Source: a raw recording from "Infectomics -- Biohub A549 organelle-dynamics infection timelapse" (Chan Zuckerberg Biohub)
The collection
Live A549 human lung adenocarcinoma cells carrying fluorescent reporters are filmed on Mantis, a combined label-free and light-sheet microscope, with or without flavivirus, to follow organelles over the course of infection. With this marker there are 16 Zika fields (well B3) and 4 uninfected control fields (well A3).

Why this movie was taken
It is one of the Zika fields (MOI 5), not chosen for what it shows. Left panel: fluorescence, green = TOMM20 (mitochondria; the archive labels the well G3BP1, and TOMM20 is inferred from the plate name and signal pattern), magenta = pAL17, a viral infection reporter. The record does not describe its design; from general knowledge, such sensors are anchored in the endoplasmic reticulum and move into the nucleus once cut by the viral protease. Right panel: label-free phase of the same field, one plane. 67 frames, 30 min apart, from 3 h to 36 h after infection (start time taken from the archive); 0.227 µm per pixel. Fluorescence is a projection that may not span the full cell depth, shown at fixed contrast with gamma 0.7; bright parts can saturate. Bleaching, drift and focus are uncorrected. Fields of one well may overlap.

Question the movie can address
Do the reporter's distribution, the mitochondria and the cells' shape or number change over this period, and if so when and in which cells?

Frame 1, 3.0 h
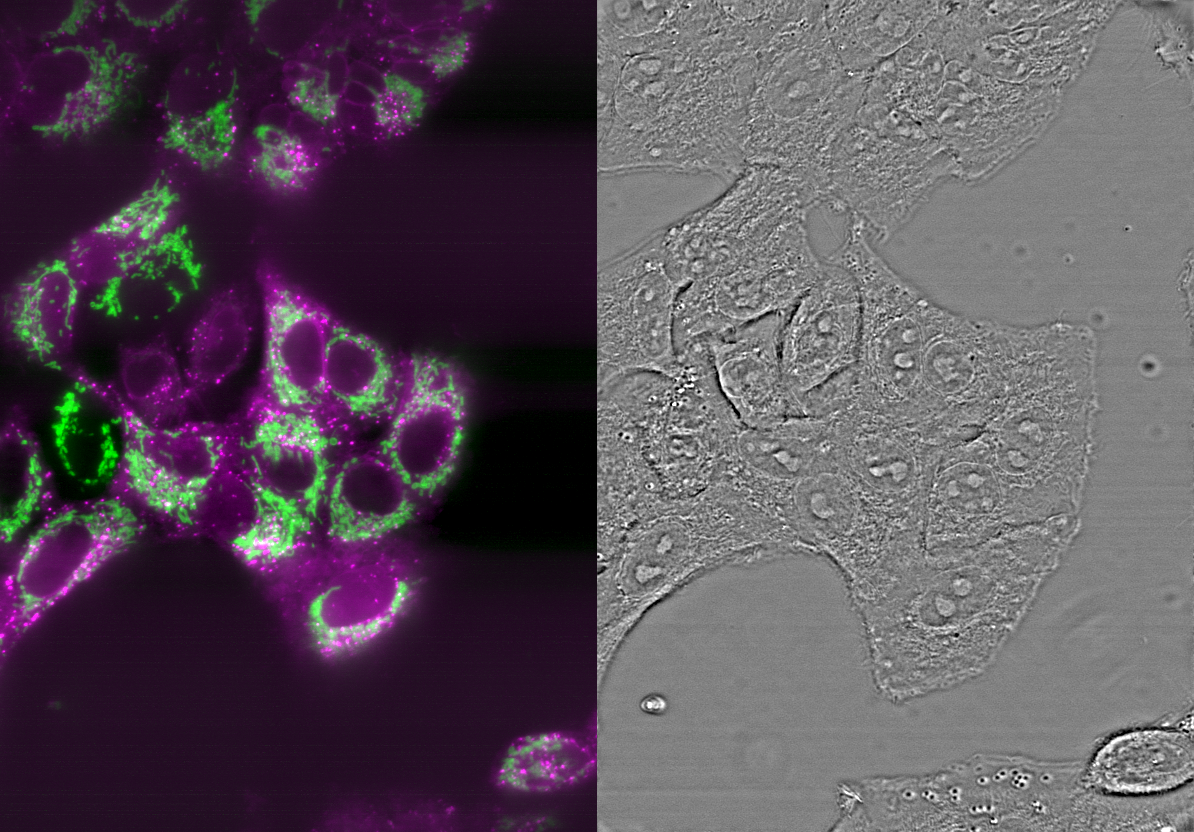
These A549 cells, an epithelial line from human lung, sit in flat, cohesive islands, and the movie asks how Zika virus reorganises them from within. Zika translates its genome as one polyprotein on the endoplasmic reticulum (ER), where the viral protease NS2B-NS3 helps cut it and replication compartments form. If pAL17 works like other ER-anchored sensors, that protease would also free its fluorescent part to enter the nucleus; in dengue-infected cells such a sensor begins to move at about 8 h and stays put in mock-infected cells [PMC9640912]. Mitochondria, marked by TOMM20 in their outer membrane, supply ATP and host MAVS antiviral signalling; they fuse, divide and contact the ER.

At 3 h the virus has probably entered many cells, but little protease should have accumulated. The cells look healthy: they are spread, with intact borders and distinct nucleoli, and most hold threadlike mitochondria around the nucleus. pAL17 lies mainly in the cytoplasm, as haze and puncta (perhaps vesicles or aggregates), leaving most nuclei dimmer. The lowest cell of the central island already has diffuse signal over its nucleus, which in a projection could come from cytoplasm above or below. Several cells in the upper group already have lobed nuclei, which pAL17 outlines like an envelope, so lobing here predates any reporter response.

Expression varies: some cells show mitochondria but almost no reporter, so they could not report infection, while two neighbours show reporter with little TOMM20. One reporter-negative cell already has clumped mitochondria, so each cell needs its own baseline.

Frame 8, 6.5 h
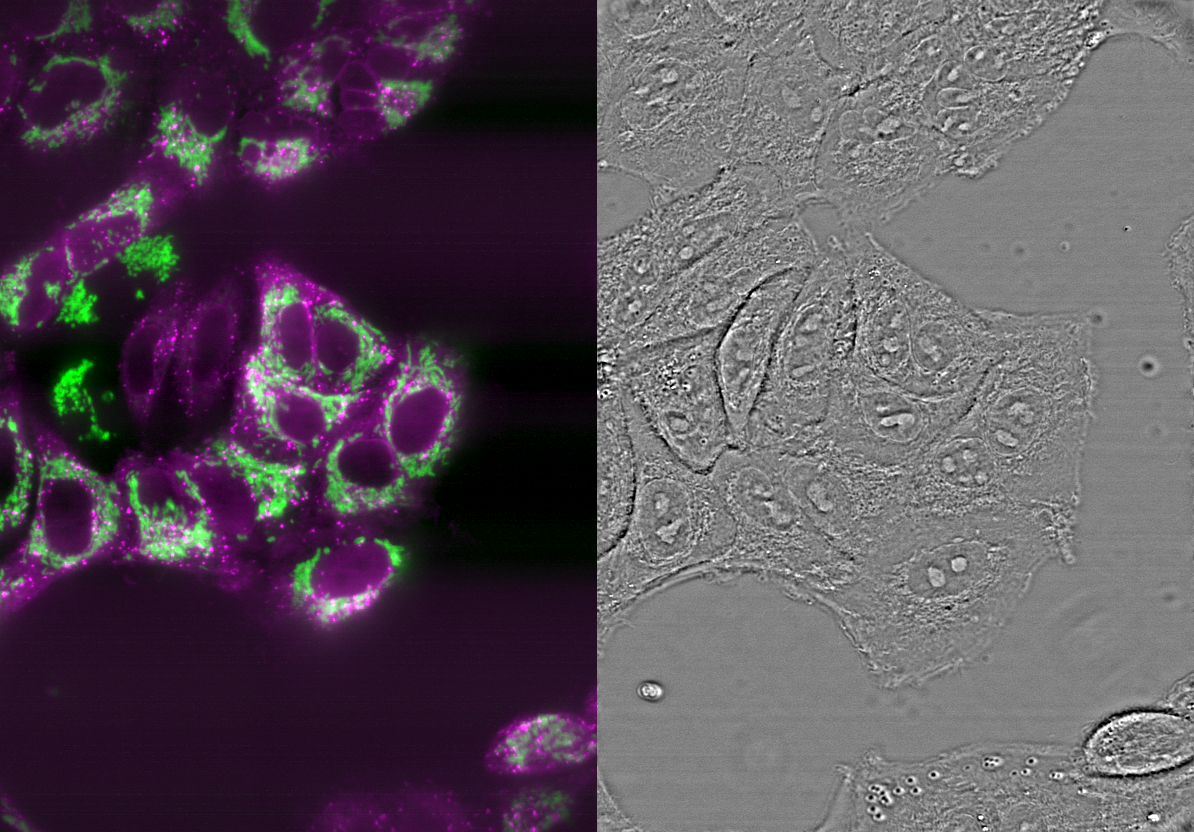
The infection still seems to be in its quiet early phase. The pAL17-expressing cells keep the reporter mainly in cytoplasmic haze and puncta, with no clear nuclear gain. In the lowest island cell the diffuse nuclear signal falls by about a third rather than rising, so it probably reflects high reporter expression or overlying cytoplasm instead of protease activity. Viral translation may have begun with too little protease to register.

The cells meanwhile behave like a motile epithelium: neighbours slide past one another, and the two TOMM20-poor cells lengthen side by side while staying attached. Nucleoli remain distinct, and no cell visibly rounds up or dies.

The clearest organelle change is in two reporter-poor cells. One gathers its perinuclear mitochondria mostly to one side by about 4 h; the other draws its looser network into two compact clusters by 5 h. Both arrangements persist. Motor-driven transport or squeezing by neighbours could do this, as could stress or infection, which these cells cannot report. Most other cells keep threadlike networks.

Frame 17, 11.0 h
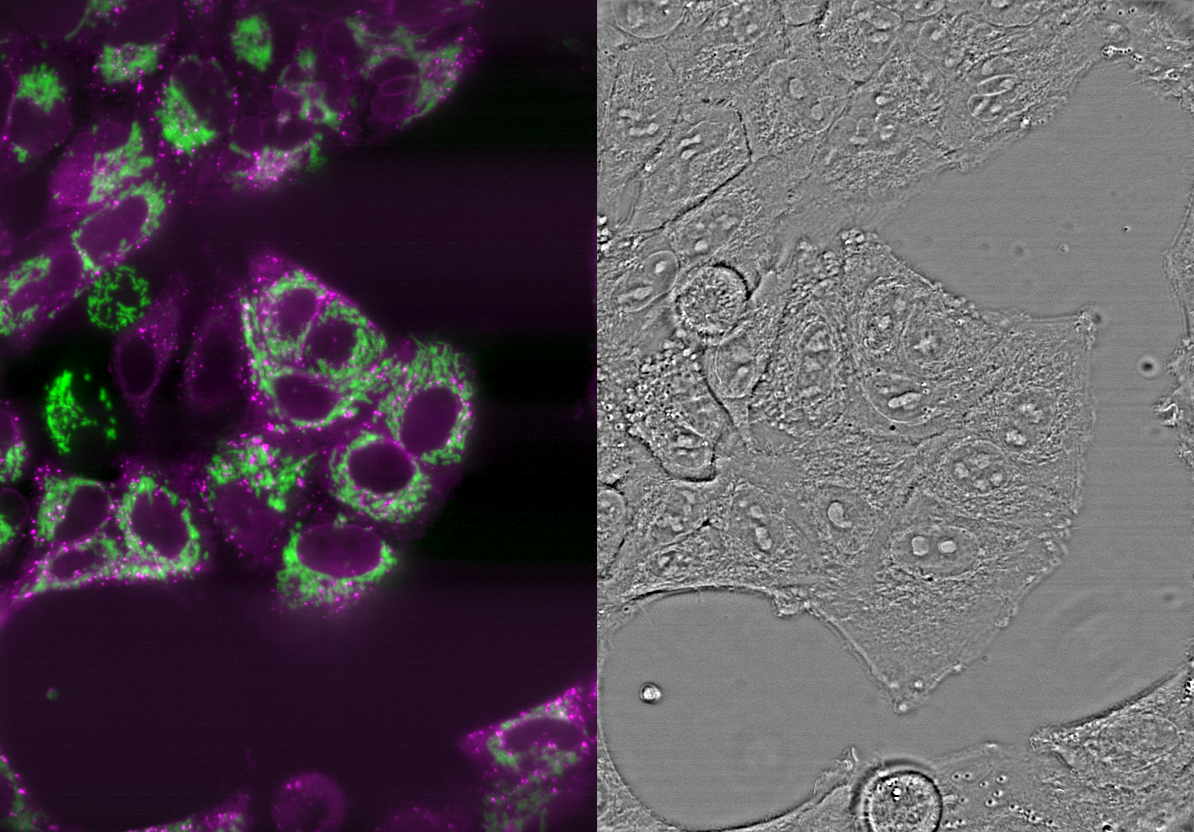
The population is still dividing, so by 11 h Zika has not imposed an obvious general cell-cycle block. A large cell in the upper-left group rounds on retraction fibres at 8 h and is two cells by 8.5 h. An island-edge cell near the lower left rounds by 8 h, cleaves at about 9.5 h, and its daughters have respread by 11 h. Their mitochondria surround new interphase nuclei, while pAL17 stays mainly cytoplasmic; nuclear envelope breakdown left no lasting nuclear enrichment.

The reporter-negative cell with two mitochondrial clusters joins them into one band by 9 h, then rounds at 9.5 h and scatters them as short fragments around a clear centre. This resembles mitosis, in which Drp1-driven fission commonly fragments the network. It has not divided by 11 h, so arrest or early death remains possible. Its earlier clustering was therefore not a stable state. A bottom-edge cell with little TOMM20, round since about 8.5 h, is also unresolved.

The other clumped reporter-negative cell keeps its mitochondria compact and looks coarser and more granular, suggesting stress of unknown cause. No established interphase cell shows a convincing nuclear rise in pAL17.

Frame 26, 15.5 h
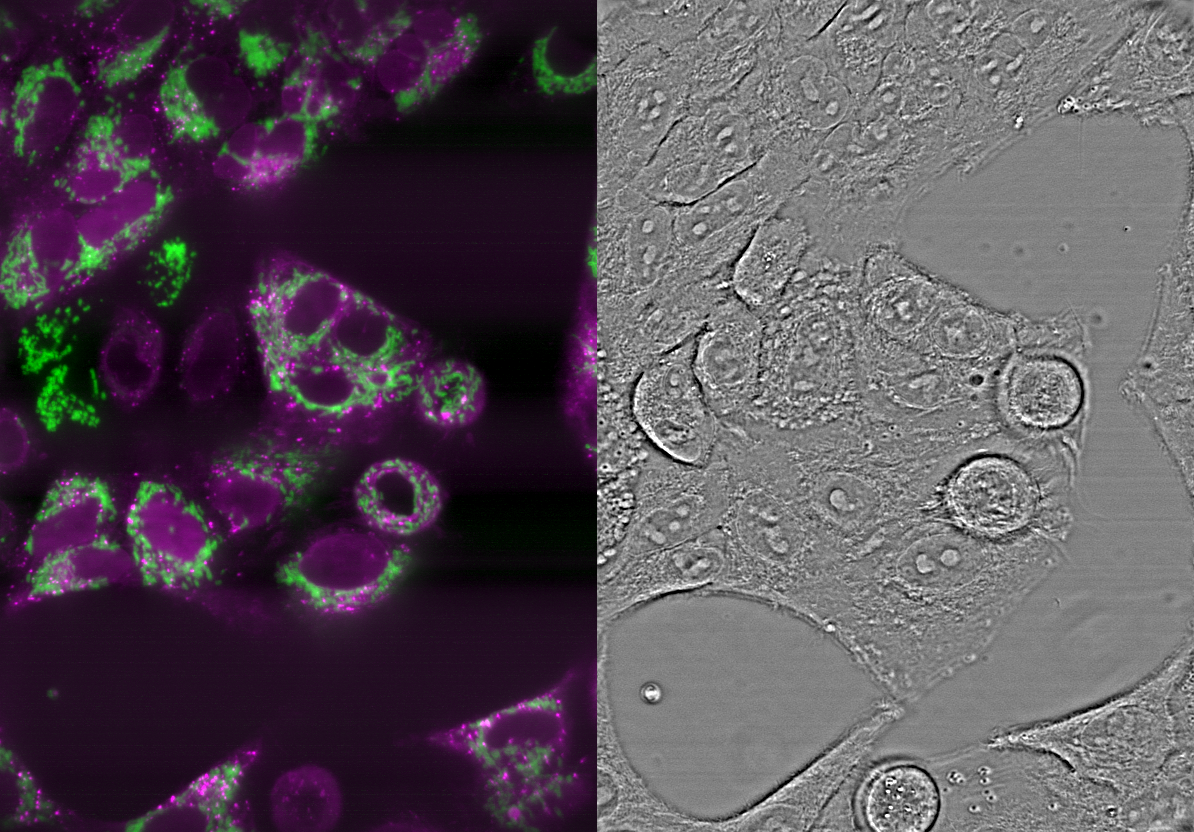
Viral protease activity has probably become detectable. Between about 12.5 and 15.5 h, pAL17 fills nuclei in the lower-left group and in an elongated upper-left cell, consistent with NS2B-NS3 freeing the reporter from the ER. In the brightest lower-left nucleus the signal more than doubles in three hours, and that cell has not divided during the movie, so mitotic mixing cannot explain the rise. The lowest island cell is not good evidence: its nuclear signal had fallen to about a third of its 3 h level by 11 h, and the small rebound near 15 h stays far below where it started. The three clustered island nuclei stay comparatively dim, so infection or reporter response is asynchronous. Responding cells keep mostly threadlike mitochondria and stay spread, so the reporter shift precedes any obvious organelle collapse.

The rounded reporter-negative cell did divide, at about 12.5 h: TOMM20 splits between two daughters that separate and begin to respread. Its roughly three-hour rounding suggests a slow mitosis.

Other roundings are less certain. A right-edge island cell rounds by 13 h and has not cleaved, the bottom-edge cell remains round, and another island cell rounds at 15.5 h with mitochondria ringing a dim centre. Mitosis, mitotic delay or early death could each explain these.

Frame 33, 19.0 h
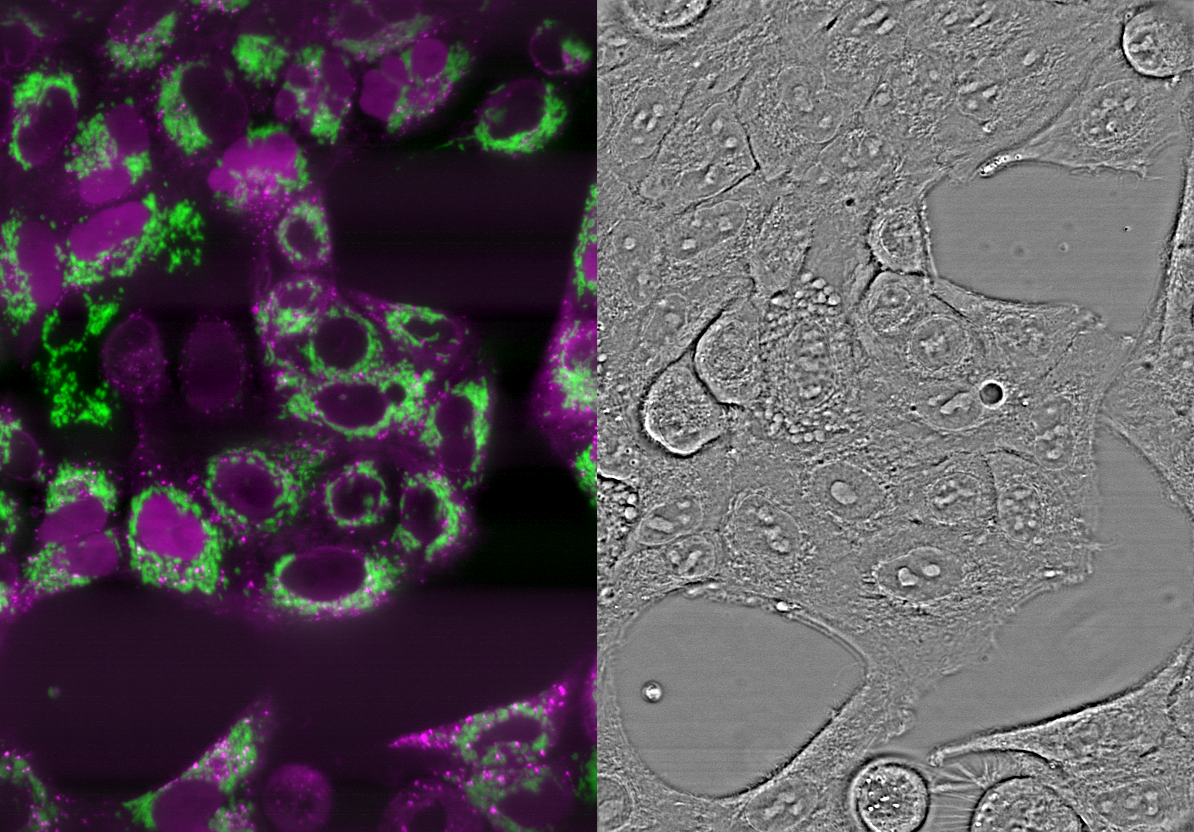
Infection and proliferation are running side by side, apparently split between cells. pAL17 has become strongly nuclear in the upper-left cells, a cell above the central island and the brightest lower-left cell, where it is now about three to four times its 12.5 h level in the last two. Protease has probably passed the reporter's threshold there, while their mitochondria stay largely extended around the nuclei. The lowest island cell goes the other way, its nuclear signal dimming further.

Both unresolved island roundings were mitoses, cleaving by 16.5 h, one after about an hour and the right-edge cell after about 3.5 h. An upper-right cell divides at about 17 h, and one of the three clustered cells rounds and splits by 18 h. The island daughters respread with dim nuclei and mitochondria encircling them, so mitosis again leaves no lasting pAL17 enrichment.

The bottom-edge cell, round for ten hours, is probably arrested or dying, and a second cell beside it rounds up on retraction fibres at 19 h. Vesicles enlarge in a TOMM20-poor cell; viral vacuolation, lipid storage or general stress could explain them.

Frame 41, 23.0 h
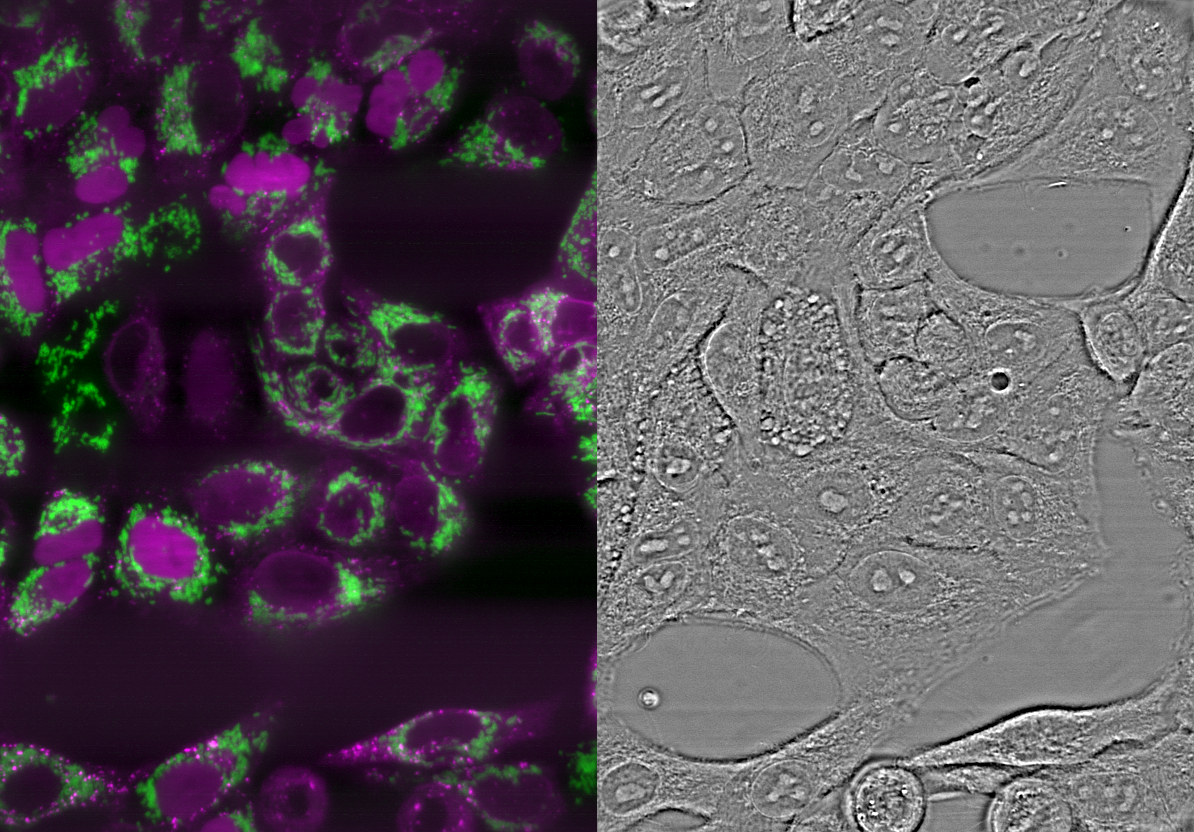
Protease-positive cells hold their state, and division continues among their dim-nucleus neighbours. pAL17 stays strongly nuclear in the upper-left group, the cell above the island and the brightest lower-left cell, which remain attached with mitochondria beside or around their nuclei. Several of these upper nuclei are lobed. Flavivirus replication compartments can indent nuclei, but in the cell above the island and its upper neighbour the lobes were already outlined within the first hours, long before the reporter filled them, so the lobing is more likely a prior feature, perhaps from earlier faulty mitosis.

A central island cell rounds by 22.5 h, its mitochondria ringing a dim centre, and becomes two daughters by 23 h. This brisk division suggests little viral interference there so far. The lowest island cell progressively gathers mitochondria at one end without a clear reporter rise, so infection cannot be inferred.

Vesicles now crowd the TOMM20-poor cell, while its weak pAL17 leaves the cause open; vesicles also become prominent in another cell to its left. At the right, a reporter-positive cell crosses the gap and meets the island, showing continued motility. Two bottom-edge cells, one rounded since 19 h, are still round but intact, supporting arrest more than completed death.

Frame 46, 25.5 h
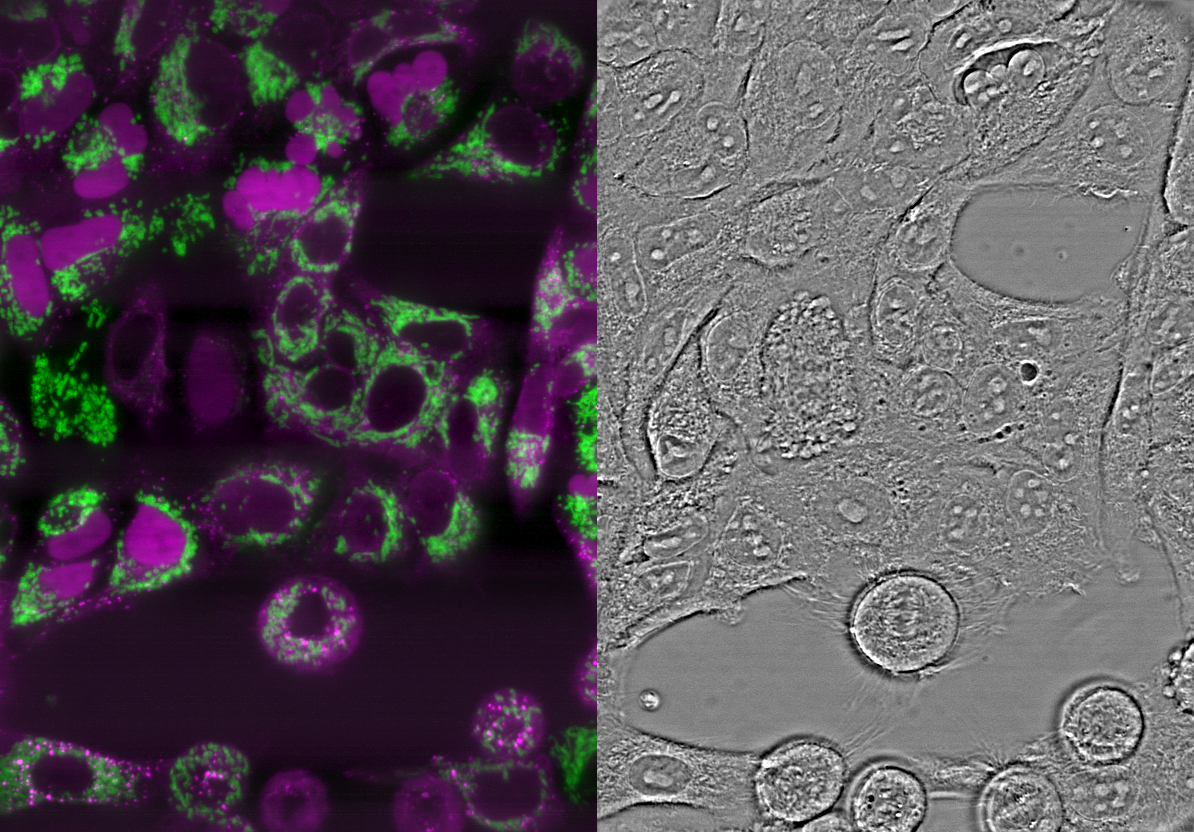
The lowest island cell is entering mitosis, so its earlier one-sided mitochondria were a reversible arrangement rather than lasting damage. Its mitochondria spread back around the nucleus by 24 h. The cell then retracts and rounds by 25.5 h, holding on by fine retraction fibres, with a central band in phase that is probably aligned chromosomes. Its withdrawal joins two cell-free gaps.

Rounding along the bottom edge is less clear. A spindle-shaped cell rounds by 24 h and has not cleaved by 25.5 h, its mitochondria scattered among pAL17 puncta. Farther along, a cell whose nucleus was filled with pAL17 up to 25 h rounds at 25.5 h and that nuclear outline disperses, as nuclear envelope breakdown would produce. Two cells that rounded hours earlier persist, so mitotic delay or early death both remain possible for them.

The reporter-negative vesicle-bearing cell on the left contracts as its mitochondrial threads become short, gathered fragments, suggesting stress or mitotic entry. Among protease-positive cells, one with a lobed nucleus develops sharply refractile lobes beside a dark cleft from 23.5 h, possibly early cytopathic change, while most others remain spread. At the right, the migrating reporter-positive cell stretches along the island's edge.

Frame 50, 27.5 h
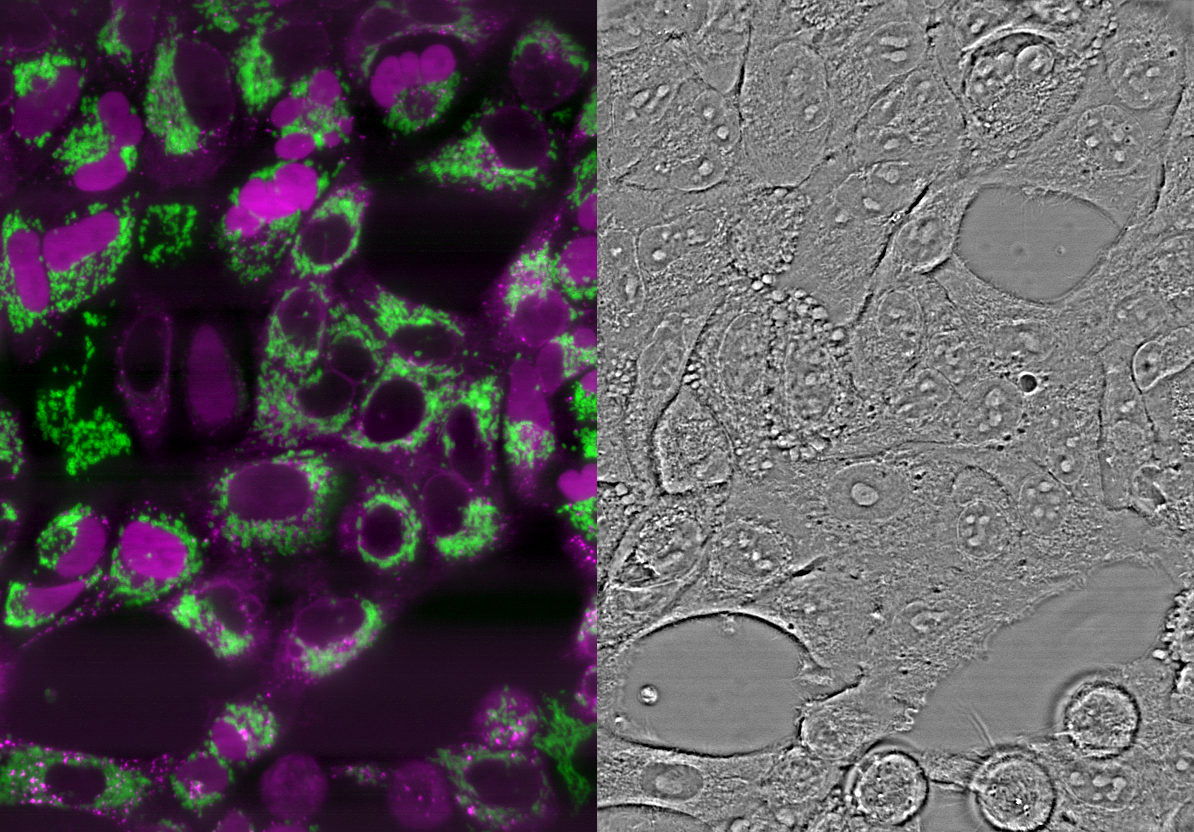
Cell division still works in this part of the island. The lowest cell completes mitosis by 26 h, parting into two daughters that bleb at their facing edges, as cortical tension often causes during cytokinesis. They respread by 27.5 h, bridging the cell-free space again, with mitochondria gathered beside new nuclei that show no strong pAL17 enrichment.

The bottom-edge cell that rounded at 25.5 h with a pAL17-filled nucleus also divides, at about 26.5 h, blebbing before two smaller, TOMM20-bearing cells settle. It took only about an hour, so likely protease activity did not block mitosis here. pAL17 overlies both centres, but these cells are too compact to call it nuclear. Three neighbours remain round and unresolved, including the spindle-shaped cell that rounded at 24 h.

More cells turn positive at the right margin, where the migrating cell and its neighbours gain diffuse nuclear pAL17 between about 25.5 and 27.5 h. Established protease-positive cells persist, and one lobed nucleus above the island brightens further. A large-nucleus island cell keeps a slight nuclear haze no stronger than at 15 h. In the TOMM20-poor cell, vesicles shift outward to its margins, exposing the nucleus. Its reporter-negative neighbour stays contracted without rounding up, which weakens mitotic entry as the explanation.

